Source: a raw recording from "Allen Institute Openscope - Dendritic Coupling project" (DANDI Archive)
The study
The project images layer 2/3 or layer 5 pyramidal neurons in visual cortex of awake, head-fixed mice free to run on a wheel, and asks whether coupling between apical dendrites and somata depends on how well visual input matches predictions.

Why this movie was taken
It is one of many recordings, not chosen for its content and possibly uneventful. It shows habitual forward natural movies. Male mouse 631188 (Rbp4-Cre;Camk2a-tTA;Ai93, 144 days), lateromedial area (LM); GCaMP6f in layer 5 pyramidal neurons brightens as calcium rises with activity. Two planes were imaged simultaneously by two-photon: left, nominal 15 µm, aimed at apical dendrites; right, nominal 300 µm, aimed at cell bodies. Bright cells can ghost at the same spot in the other panel. Movies: 'worms' 0.8-9.8 s, 'Touch of Evil' 10.8-19.8 s, 'worms' 20.8-29.8 s, 'flower' 30.8-39.8 s, 'Touch of Evil' 40.8-44.4 s, with 1 s blanks between. Mean running speed per 2.2 s stays between -3 and 3 cm/s. Raw rate 10.7 Hz, 3 frames averaged per frame (about 0.28 s); motion-corrected and denoised by the authors; fixed contrast set separately per panel; no bleaching correction by the preparers; scale not recorded.

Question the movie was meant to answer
What activity appears in the dendritic and cell-body planes during familiar movies, and does it relate between planes or to movie timing?

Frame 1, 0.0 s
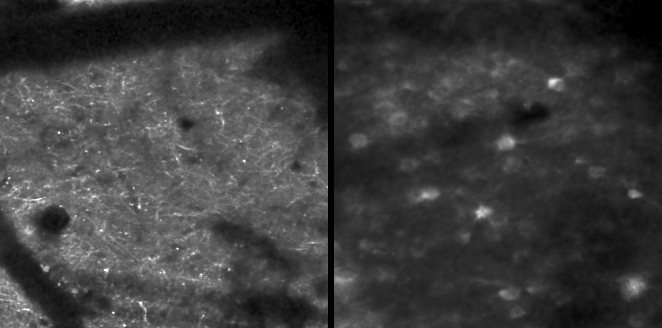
Layer 5 pyramidal neurons in area LM span the cortical depth: a soma gathers basal input and fires, while an apical dendrite climbs to a tuft near the pia, where long-range, including feedback, axons are known to synapse. Back-propagating spikes can carry somatic firing up the trunk, and tuft calcium spikes can drive bursts downward, so the two compartments may be tightly or loosely coupled. GCaMP6f reports calcium in both, and the experiment asks whether their activity rises together, or follows the movies, when visual input is familiar and predictable.

At this moment the first 'worms' clip has not started, so this is a baseline. In the superficial plane, fine dendritic segments and bright puncta form a dense mesh, interrupted by unlabelled blood vessels, a broad one along one edge and a round one probably diving into cortex. In the deeper plane, a few somata stand out, one with stubby processes radiating from it, among dimmer cells, some ring-shaped because the indicator is largely excluded from the nucleus. The bright somata may be active, or may simply hold more indicator or high resting calcium; one frame cannot distinguish these. Nor can any dendrite here be assigned to a particular soma.

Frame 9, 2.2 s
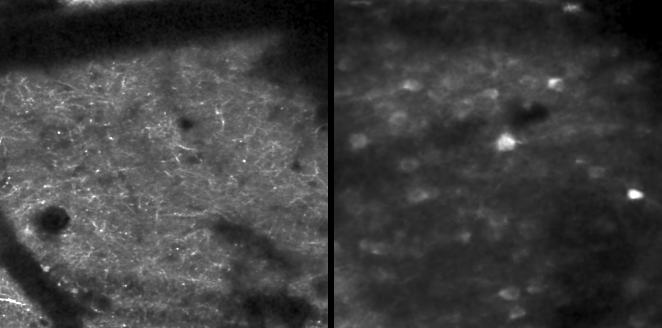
Layer 5 somata take turns being active rather than responding together. The soma with radiating processes and the large diffuse one near the plane's edge are still bright at 0.3 s but have largely faded by 0.8 s, as does a third more modestly. This settles part of the opening ambiguity: their brightness was mostly transient calcium, probably from recent spiking, now being cleared.

A small soma at the side of the field, slightly brighter by 0.3 s, is intensely bright by 0.8 s, with thin neurites briefly visible. It stays bright beyond 2 s, suggesting a burst or repeated spikes. Its rise had begun before 'worms' appeared, so clip onset probably did not trigger it. The soma beside the dark vessel jumps at 2.2 s, while several others brighten modestly from about 2.0 s, well into the clip.

In the tuft plane, two dendritic stretches bright at baseline fade early, and another, beyond the oblique vessel, lights up at 2.2 s. It coincides with the soma's jump, but one coincidence cannot establish that they belong to one cell.

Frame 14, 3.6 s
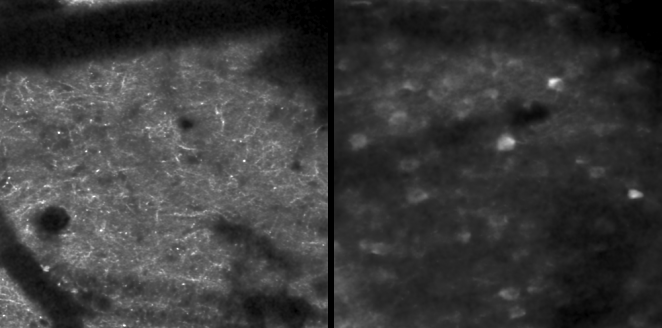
The layer 5 soma beside the dark vessel completes its calcium rise and starts to recover. It peaks at 2.5 s, when a short process leaving it is also clear, then dims through 3.6 s without reaching the level of its neighbours. A rise over a few tenths of a second followed by slower decay fits a brief burst of spikes, with calcium then being pumped out and GCaMP6f unbinding. The small soma at the side also declines, so its long active period is probably ending, and two dimmer somata fade too. The soma on the vessel's other side stays bright, which could be sustained firing or simply high resting signal.

The tuft stretch beyond the oblique vessel is already fading at 2.5 s, while the soma is still climbing, and is near background by 2.8 s. This timing does not count against their link, because calcium signals in layer 5 neurons of primary visual cortex rise and decay more slowly in the soma than in its dendrites (PMC6974354). The rest of the tuft mesh changes little, and 'worms' plays throughout, so no clip onset or offset explains these declines.

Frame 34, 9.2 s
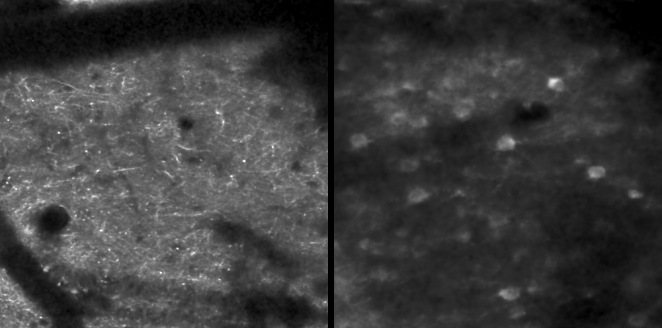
Layer 5 somata keep firing in relay. One low in the field is active near 4.5 s and again near 6.1 s, the ring-shaped soma near mid-field at 6.4 s, one among the crowded upper cells at 7.0 s and one near the lower edge at 8.1 s. Each dims within about a second, as expected for brief bursts, and another soma is brightening at 9.2 s. With 'worms' playing throughout, no clip boundary explains this sequence; different cells may prefer different moments of the clip, but only repeats could show that. The soma across the vessel stays steady, favouring high resting signal over sustained firing.

In the tuft plane, several separated dendritic stretches brighten abruptly and together at 7.8 s, stay bright at 8.1 s, are already fading by 8.4 s and are dim by 8.7 s. They could be branches of one tuft carrying a shared calcium event, or different cells receiving common input. A diffuse upper soma at the side rises and falls with them, and the lower-edge soma follows from about 8.1 s, so each is a possible partner that cannot be traced. The earlier somatic transients have no comparably clear tuft partner.

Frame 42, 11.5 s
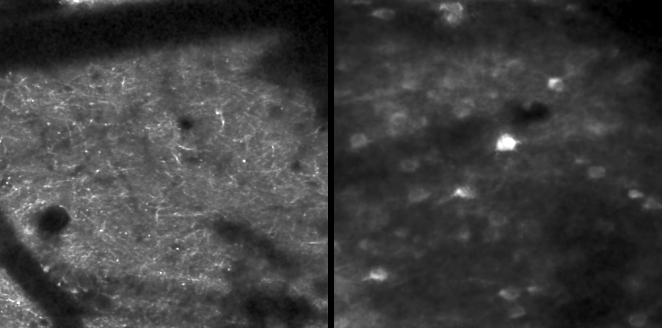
Several layer 5 neurons now become active together, a change from the earlier relay, just after 'Touch of Evil' starts at 10.8 s. By 11.2 s a small soma with thin processes, another low in the field and a large one at the upper edge have brightened. By 11.5 s they are brighter still, and the soma beside the dark vessel jumps nearly to its 2.5 s peak, suggesting another strong burst. The timing fits a response to clip onset or opening content, but one onset could be coincidence; the same clip returns at 40.8 s.

Activity also continues through the preceding blank: a soma in the upper crowd peaks near 10.3 s and one near the lower edge at 10.6 s, perhaps reflecting offset responses or ongoing firing. The low soma also rises weakly at 10.1 s, so it is not purely onset-driven.

Most of the tuft plane stays quiet at 11.5 s, but the dendrite beyond the oblique vessel brightens again with the vessel-side soma, at about half its 2.2 s strength. This second coincidence makes it a better candidate for that cell's own tuft. The tufts of the other active cells may lie outside this thin plane, or their spikes may not spread far into them.

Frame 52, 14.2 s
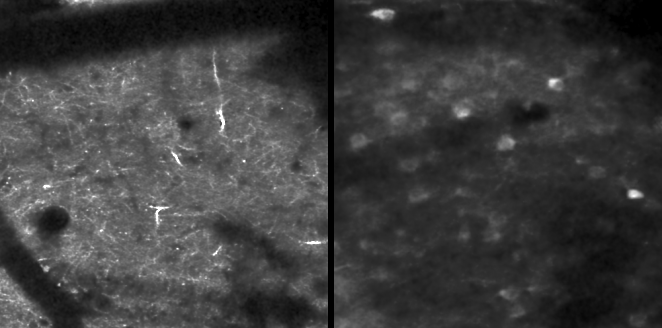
Dendritic branches in the tuft plane now undergo a strong calcium event, the clearest tuft activity since the group near 8 s. At 14.0 to 14.2 s, a long stretch near the broad vessel, a forked segment and several shorter pieces brighten together from faintly visible baselines. Their near-synchrony favours branches of one tuft, perhaps driven by a dendritic calcium spike or back-propagating burst, though input shared by several cells remains possible. Their filament shapes match no bright soma, so they are not ghosts.

The layer 5 somata that rose after 'Touch of Evil' began have mostly recovered, returning the population to its relay. The vessel-side soma stays bright at 12.0 s, when the dendrite beyond the oblique vessel has already cleared, then decays by 13.4 s. A small soma at the side peaks around 12.3 to 12.8 s and stays bright; one low in the field flashes at 13.7 s. An upper-edge soma is already rising at 13.7 s, before the tuft, and peaks with it at 14.2 s, while one in the upper crowd jumps at 14.0 s. The second matches the tuft's onset better, but neither can be traced to it. The clip is mid-play, so no boundary explains the event.

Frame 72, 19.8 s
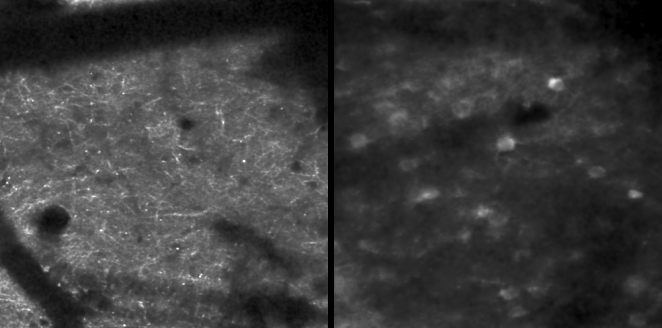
The tuft event ends as a unit. The long stretch, forked segment and shorter pieces have all dimmed sharply by 15.1 s and are near baseline by 16.2 s. This shared decay, like their shared rise, fits one tuft's calcium event, though common input to several cells remains possible. No comparable tuft event appears through the rest of the clip.

The layer 5 somata follow different courses. The one in the upper crowd dims alongside the tuft. The one at the upper edge dims too, but rises again at 15.4 s with no new tuft event, which makes it the weaker candidate partner. The small soma at the side instead brightens further by 15.1 s as the tuft fades, then declines over several seconds, probably after renewed spiking and a larger calcium load.

The somatic relay continues without clear tuft partners: a soma left of mid-field rises from 17.0 s, peaks near 19.0 s and lingers, and another, closer to mid-field, brightens by 19.8 s. That last rise coincides with the end of 'Touch of Evil', but leaves too little time to suggest an offset response.

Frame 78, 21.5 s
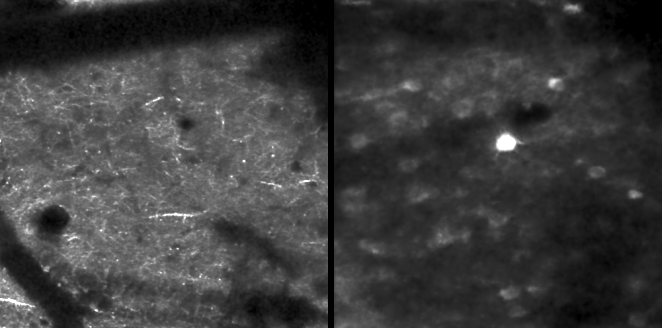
The layer 5 soma beside the dark vessel fires two strong bursts, the first without a clear tuft partner. It jumps at 20.1 s, just after 'Touch of Evil' ends, peaks near 20.4 s and decays through 20.9 s. It is then driven up again, slightly at 21.2 s and strongly at 21.5 s, before its calcium has fully cleared.

Between these peaks, at 21.2 s, widely separated dendritic stretches in the tuft plane brighten abruptly and together, and most remain bright at 21.5 s. Among them is the dendrite beyond the oblique vessel, which also lit up with this soma at 2.2 and 11.5 s but stayed dark at 20.1 s. A soma can fire without its tuft: in primary visual cortex about 40% of layer 5 somatic transients fade before reaching the distal tuft (PMC6974354). The other stretches may belong to other cells, since an upper-edge soma, one in the upper crowd with a long process and a diffuse low patch also rise at 21.2 s.

The tuft event follows 'worms' onset by about 0.4 s, yet no comparable event followed the first 'worms' onset, so an onset response remains tentative. In the blank, the crowd soma seen near 10.3 s brightens again at 20.1 s, again just after a clip ends, while a lower-edge one peaks around 20.4 to 20.7 s.

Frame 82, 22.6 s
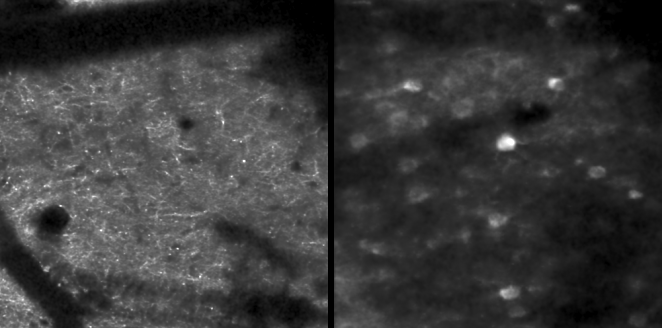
The dendritic calcium event collapses quickly while the layer 5 soma beside the dark vessel recovers slowly. Most of the bright tuft stretches dim sharply together by 21.8 s, but the dendrite beyond the oblique vessel stays clearly bright then and clears only by 22.1 s, so the stretches probably belong to more than one cell. The vessel-side soma is still near its peak at 21.8 s and declines gradually through 22.6 s. The longer dendritic signal fits its strong burst, and the somatic lag fits slower somatic calcium rather than separate cells.

A diffuse, speckled patch low in the deep plane also fades with the rest of the tuft stretches by 21.8 s, making it a possible partner for them. The upper-crowd soma with the long process dims until 22.1 s, then brightens again by 22.6 s without a new tuft event, so its probable renewed firing does not visibly engage these dendrites.

The relay moves on: a soma below mid-field and one near the lower edge brighten at 22.6 s, well into 'worms', with no clip boundary to explain them.

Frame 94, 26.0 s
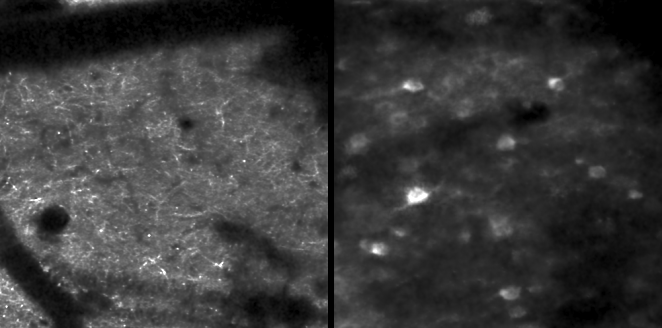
Layer 5 neurons and tuft dendrites light up together twice within this interval. At 23.7 to 24.0 s, many short dendritic pieces around and below the round vessel brighten with a soma in the upper crowd, one near the upper edge and a speckled patch near the small side soma, then all fade within about a second. This tuft event is about as extensive as the next one.

The ring-shaped soma left of mid-field stays dim through 25.4 s, rises at 25.7 s and by 26.0 s is the brightest cell in the plane, with processes visible on both sides, so it probably fired a strong burst. The upper-crowd soma with the long process re-brightens alongside it, as do a low soma and an upper-edge one. In the tuft plane, branching stretches low in the field, plus some near the round vessel, also rise at 25.7 s and are bright at 26.0 s. One short low segment was already active from 24.3 s, possibly a local dendritic event. Tuft and soma start in the same frame, so neither visibly leads, and several active somata leave the partner undecided.

Meanwhile the vessel-side soma keeps decaying. 'Worms' is mid-play, so no boundary explains either event.

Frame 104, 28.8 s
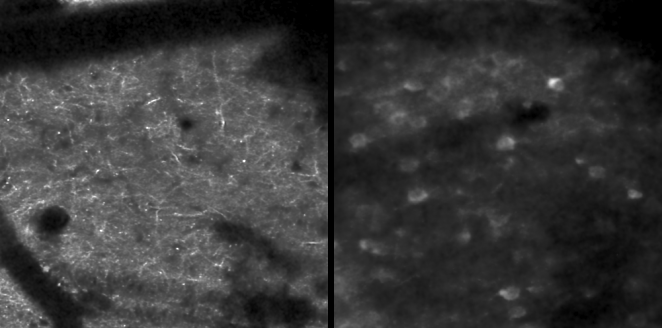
The joint event of 26.0 s dissolves, with tuft calcium falling much faster than somatic calcium. The low tuft branches and those near the round vessel have largely dimmed by 26.5 s, whereas the ring-shaped layer 5 soma is still bright then and fades gradually to a dim ring by 28.8 s. Slower somatic calcium or longer somatic spiking could explain the difference, so it does not identify a partner.

The co-active somata also part ways: the upper-edge cell fades by 26.5 s, while the upper-crowd cell and its long process stay bright until about 26.8 s. The low soma dims by 26.5 s, then its immediate neighbour brightens at 27.4 s, so adjacent cells can fire separately.

In the tuft plane, a short curved segment brightens at 28.2 s, and a separate short stretch nearby at 28.8 s. That stretch belonged to the group active at 21.2 s but now brightens weakly while the rest of the group stays dark, so it may be a separate cell or an independent branch. No soma clearly jumps with either, so these may be local dendritic events or belong to cells outside the somatic plane. 'Worms' continues throughout, so no clip boundary explains them.

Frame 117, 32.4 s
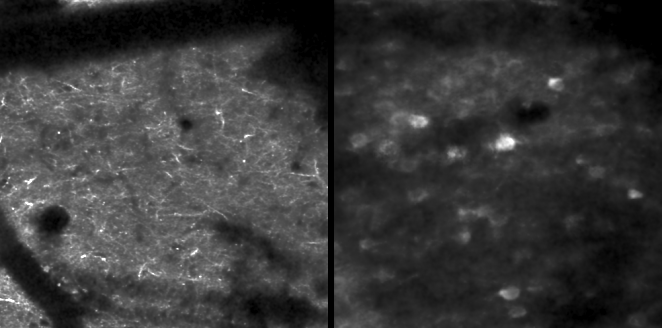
One group of layer 5 tuft dendrites fires a strong calcium event while the somatic plane is almost silent. From 29.0 s, late in 'worms', a long stretch near the broad vessel, a forked segment and several separated pieces brighten together, peak at 29.3 s and mostly clear by 30.4 s. They are the pieces that fired at 14.2 s, and their return as a set strengthens the case for branches of one tuft. No soma jumps at 29.0 to 29.3 s; a lower-edge soma and a diffuse patch at the side are bright only at 29.9 s. In primary visual cortex almost every layer 5 tuft event also appears in the soma (PMC6974354), so this tuft's soma probably lies outside the plane.

In the blank, the upper-crowd soma that rose after the two previous clips brightens again from 30.2 s. After 'flower' begins at 30.8 s, a branching dendrite at the side, one beside the dark elongated vessel and mid-field cells brighten at 31.3 to 31.6 s. Two short stretches follow at 31.8 s with a low mid-field soma. By 32.4 s the vessel-side soma jumps, again with the dendrite beyond the oblique vessel, as several upper cells, low branches and some near the round vessel light up. These occupy the region of the 26.0 s event but are different segments. 'Flower' has played only once.

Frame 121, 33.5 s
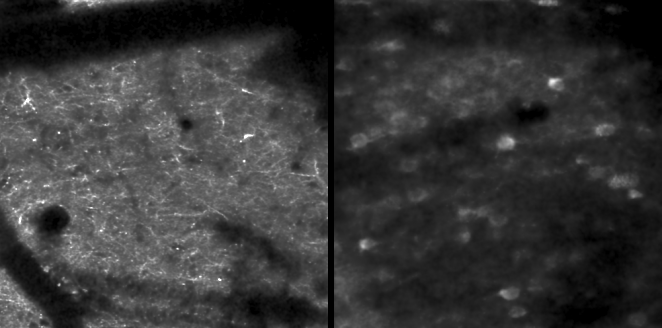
Layer 5 activity passes to a new set of somata and tuft branches. The low branches, those near the round vessel and the dendrite beyond the oblique vessel all clear by 33.0 s, so the group of 32.4 s fades almost together. The branching dendrite at the opposite side, strongest at 31.6 s and nearly dark by 32.4 s, then flickers back at 33.0 s at about a third of its strength and is gone by 33.5 s. It is therefore probably a separate tuft, or a separately driven branch.

The vessel-side soma peaks at 32.7 s and then decays, while the co-active upper cells fade by 33.0 s, consistent with shorter bursts. A soma with a fine process, on the other side of the plane, brightens at 33.0 s alongside the flicker, but the match is only temporal.

At 33.2 s a compact, branching dendrite lights up, and two short stretches that fired at 31.8 to 32.1 s fire again. A low mid-field soma brightens with these stretches both times, which makes it their best candidate partner. The compact dendrite strengthens by 33.5 s, as do a speckled patch near the small side soma and a low soma. That patch was also active in the tuft event of 24.0 s, and some of the same pieces near the round vessel return with it now. 'Flower' is mid-play, so no clip boundary explains this handover.

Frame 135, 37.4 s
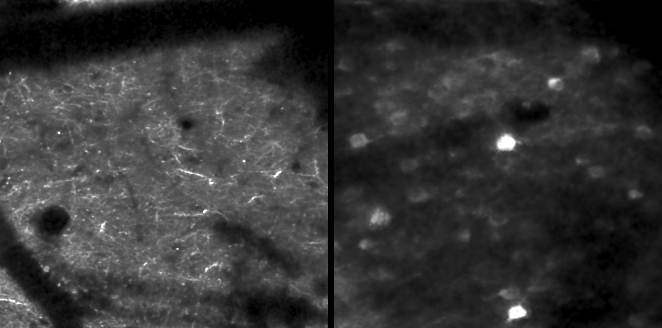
Layer 5 activity passes through several separate groups, ending in another joint somatic and tuft event. The compact branching dendrite clears by 34.1 s. A corner soma flashes around 34.1 s, a low one builds up to 34.3 s, and a lower-edge one flashes at 34.9 s, while the tuft stays quiet.

By 35.5 s, a soma with a long process (not the upper-crowd cell noted earlier, but one below it near the plane's side), the low soma and two upper cells brighten as a dendritic stretch near the broad vessel and a few short pieces light up. The dendrites clear by 36.0 s, but the soma with the process is brighter still, then falls sharply by 36.9 s. This again shows briefer tuft calcium without establishing a link.

A sharply angled dendrite near the round vessel and several separate short pieces are bright at 36.9 s, when an upper soma flashes with them. They are gone by 37.4 s, when a different, widely spread set of branches is active. The vessel-side soma, a lower-edge soma and a speckled one left of mid-field jump with this second set. The dendrite beyond the oblique vessel brightens with them, as it has with most of the vessel-side soma's earlier jumps. 'Flower' continues throughout, so clip boundaries explain none of these changes.

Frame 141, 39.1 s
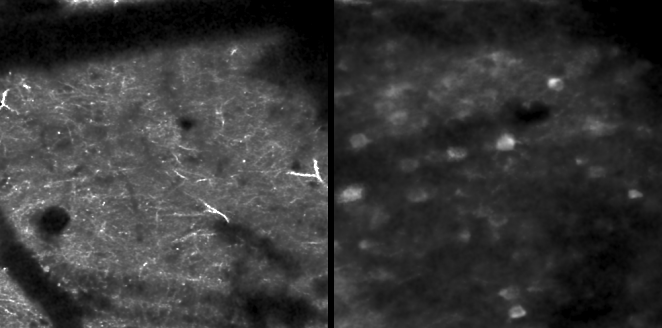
The layer 5 network falls nearly quiet, then an intense tuft event brings back dendrites seen earlier in 'flower'. The widespread branches active at 37.4 s are mostly dim by 37.7 s, while the vessel-side and lower-edge somata decay over more than a second, again showing briefer calcium in thin dendrites. A speckled soma left of mid-field, also bright at 37.4 s, fades by about 38.3 s.

By 38.8 s, the branching dendrite at the side and the one beside the dark elongated vessel are bright, the same pair that fired at 31.3 to 31.8 s. Their return together suggests one tuft or shared input. Dendrites at the opposite edge, not active then, fire with them, and more short pieces join by 39.1 s, so several tufts may be involved.

A speckled cell near the vessel-side soma rises faintly at 38.5 s and clearly by 38.8 s, while a soma at the plane's edge rises at 38.8 s and strengthens by 39.1 s. Both rises fit dendrite–soma coupling. However, the edge soma stayed silent and the speckled cell barely rose when the pair fired at 31.6 s, so neither is an established partner. 'Flower' continues, so no clip boundary explains this recruitment.

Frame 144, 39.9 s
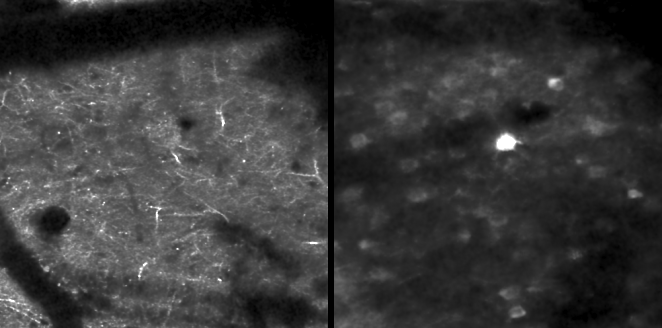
The layer 5 network hands over from one group of tuft branches and somata to another, and the vessel-side soma fires one of its strongest bursts. The first dendrites, at the side, beside the elongated vessel and at the opposite edge, dim sharply by 39.7 s. The speckled cell and the edge soma fade alongside them and are weak by 39.7 s, so both remain plausible but unproven partners.

At 39.7 s the set with the long stretch and forked segment, which fired at 14.2 and 29.3 s, returns at about half strength together with other pieces, just as the vessel-side soma jumps. By 39.9 s the dendrites are already dimming while the soma is brighter still, with a process leaving it. The forked set fired twice without this soma, and different branches were active at 21.5 and 37.4 s, so its company here may be coincidence. The dendrite beyond the oblique vessel is also bright. It has now accompanied this soma's jumps at 2.2, 11.5, 21.5, 32.4, 37.4 and 39.7 s, missing only that of 20.1 s, which makes it the best candidate for this cell's own tuft.

Both rises are evident before 'flower' ends at 39.8 s, so clip offset probably did not trigger them. Which compartment led is unresolved.

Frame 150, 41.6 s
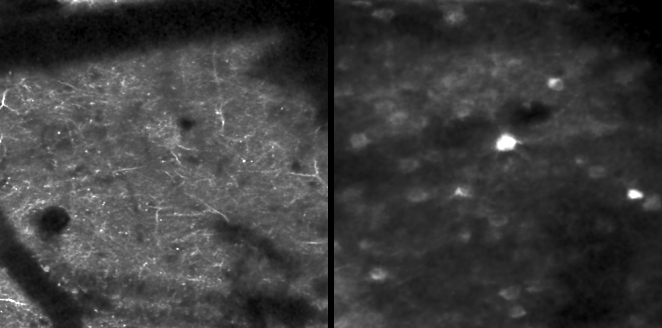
The return of 'Touch of Evil' at 40.8 s recruits layer 5 neurons much as its first showing did. By 41.3 s a small mid-field soma with fine processes, a low one and an upper-edge one brighten, and at 41.6 s the vessel-side soma, still decaying until then, jumps again. They are the cells active at 11.2 to 11.5 s, in the same order and at similar delays. This strengthens the case for a clip-locked response, although two showings are few. The vessel-side soma and an upper-edge one also rose soon after 'worms' began at 20.8 s, so part of it may be a general onset response.

In the blank, the upper-crowd soma that rose after each earlier clip peaks again at 40.2 s. It has now fired 0.3 to 0.6 s after all four clip ends and hardly at all in between, which fits a response to clip offset. The small side soma rises from 40.2 s and jumps at 40.5 s, so 'Touch of Evil' did not trigger it.

The forked set of 39.7 s fades and does not return with the new vessel-side burst, weakening that link. The dendrite beyond the oblique vessel does brighten with it at 41.6 s, strengthening theirs, and dendrites at the opposite edge light up too. A compact low dendrite flashes at 40.2 s without a recurring partner.

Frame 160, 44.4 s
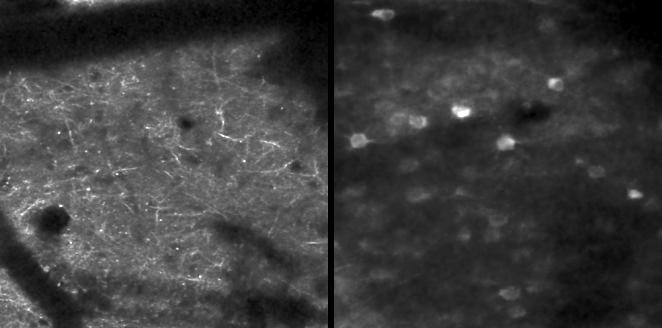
Layer 5 tuft dendrites fire several overlapping events after the onset response, and somata join later. The dendrites at the opposite edge fade by 42.2 s, as the branching dendrite at the side and the one beside the elongated vessel, the pair of 31.6 and 39.1 s, reach their peak while the vessel-side soma is still near its own. The dendrite beyond the oblique vessel stays bright alongside that soma until 42.2 s. By 42.5 s the forked set of 14.2 and 29.3 s lights up, is strongest at 42.7 to 43.0 s and mostly clears by 43.6 s, again with no soma clearly jumping at its onset.

At 43.0 s a third set joins: the stretches that fired together near 8 s. The diffuse upper soma at the side that rose with them then rises again now, more weakly. These handovers between recurring sets suggest distinct tufts, the last with a plausible soma.

An upper-edge soma brightens from 43.3 s, a speckled low one at 43.6 s, and one in the upper crowd at 43.9 s, strengthening by 44.4 s beside another crowd cell. The first three are the cells that fired between 13.7 and 14.2 s, again about 3 s into this clip. Somatic timing thus repeats while the forked set comes over a second earlier, weakening their suspected partnership. New mid-field tuft branches glow at 44.4 s.

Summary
Layer 5 pyramidal neurons integrate input at a deep soma and a superficial tuft. GCaMP6f shows calcium at both levels, but the trunks joining them are not imaged. From 0 to 10 s somata took turns in brief transients that probably reflect bursts. Several rose together after 'Touch of Evil' began (11.2 to 11.5 s), with the vessel-side soma strongest, and the same cells followed its return (41.3 to 41.6 s). The vessel-side soma also jumped near 2.2, 20.1, 21.5, 32.4, 37.4 and 39.7 s.

The tuft plane was mostly quiet between abrupt events in which separated branches brightened together, notably near 7.8, 14.2, 21.2, 24.0, 26.0, 29.3, 31.6, 32.4, 33.2, 37.4, 38.8, 39.7 and 42.2 to 43.0 s. The same sets returned: one with a long stretch and a forked segment (14.2, 29.3, 42.7 s, weaker at 39.7 s), a branching dendrite at the side with one beside the elongated vessel (31.6, 39.1, 42.2 s), and a third at 8 and 43 s. This points to several distinct tufts.

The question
This movie answers the question partly. It shows sparse somatic transients and brief, multi-branch tuft events. The best link between planes is one dendrite beyond the oblique vessel. It brightened with seven of the vessel-side soma's eight jumps, failing only at 20.1 s, and their signals correlate (r = 0.70; at most 0.29 when one is shifted in time). Other links are weaker, such as a diffuse upper soma with the set at 8 and 43 s. The forked set has no consistent somatic partner. Without traced trunks no pair is proven, and 0.28 s sampling hides which compartment leads.

Somatic activity relates to movie timing. The two 'Touch of Evil' openings recruited similar cells in similar order (r = 0.55 over 3.6 s, near the maximum for any starting time and higher than for other clip openings, at most 0.23). One upper-crowd soma fired 0.3 to 0.6 s after all four clip ends. Tuft events showed no such repetition (r near 0). Two showings and four offsets are few, and much activity is mid-clip. Nothing here tests unexpected input.

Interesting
1. The forked tuft set fires at 14.2, 29.3 and 42.7 s, and more weakly at 39.7 s, with no consistent somatic partner. At 29.3 s the somatic plane is almost silent. In primary visual cortex nearly every layer 5 tuft event also appears in the soma (PMC6974354), so a soma outside the plane is likelier than an isolated dendritic spike. I am sure the set recurs, and unsure of its cause. Tracing the trunk in a volume stack would test this.

2. The vessel-side soma and the dendrite beyond the oblique vessel probably belong to one cell, with coupling that failed at 20.1 s. Such losses are known: about 40% of somatic transients fade before the distal tuft (PMC6974354). Confidence is moderate. Whole-session correlation and trunk imaging would settle it. The dendrite's calcium clears within about half a second, while the soma takes 0.5 to 2 s, in keeping with the slower somatic signals reported there.

3. One upper-crowd soma brightens in every blank and hardly elsewhere, so it may signal clip offset. Confidence is moderate, because it was found among 68 sites with only four offsets. Repeating the test on the rest of the session, and with blanks of varied timing, would separate offset from rhythm or chance.

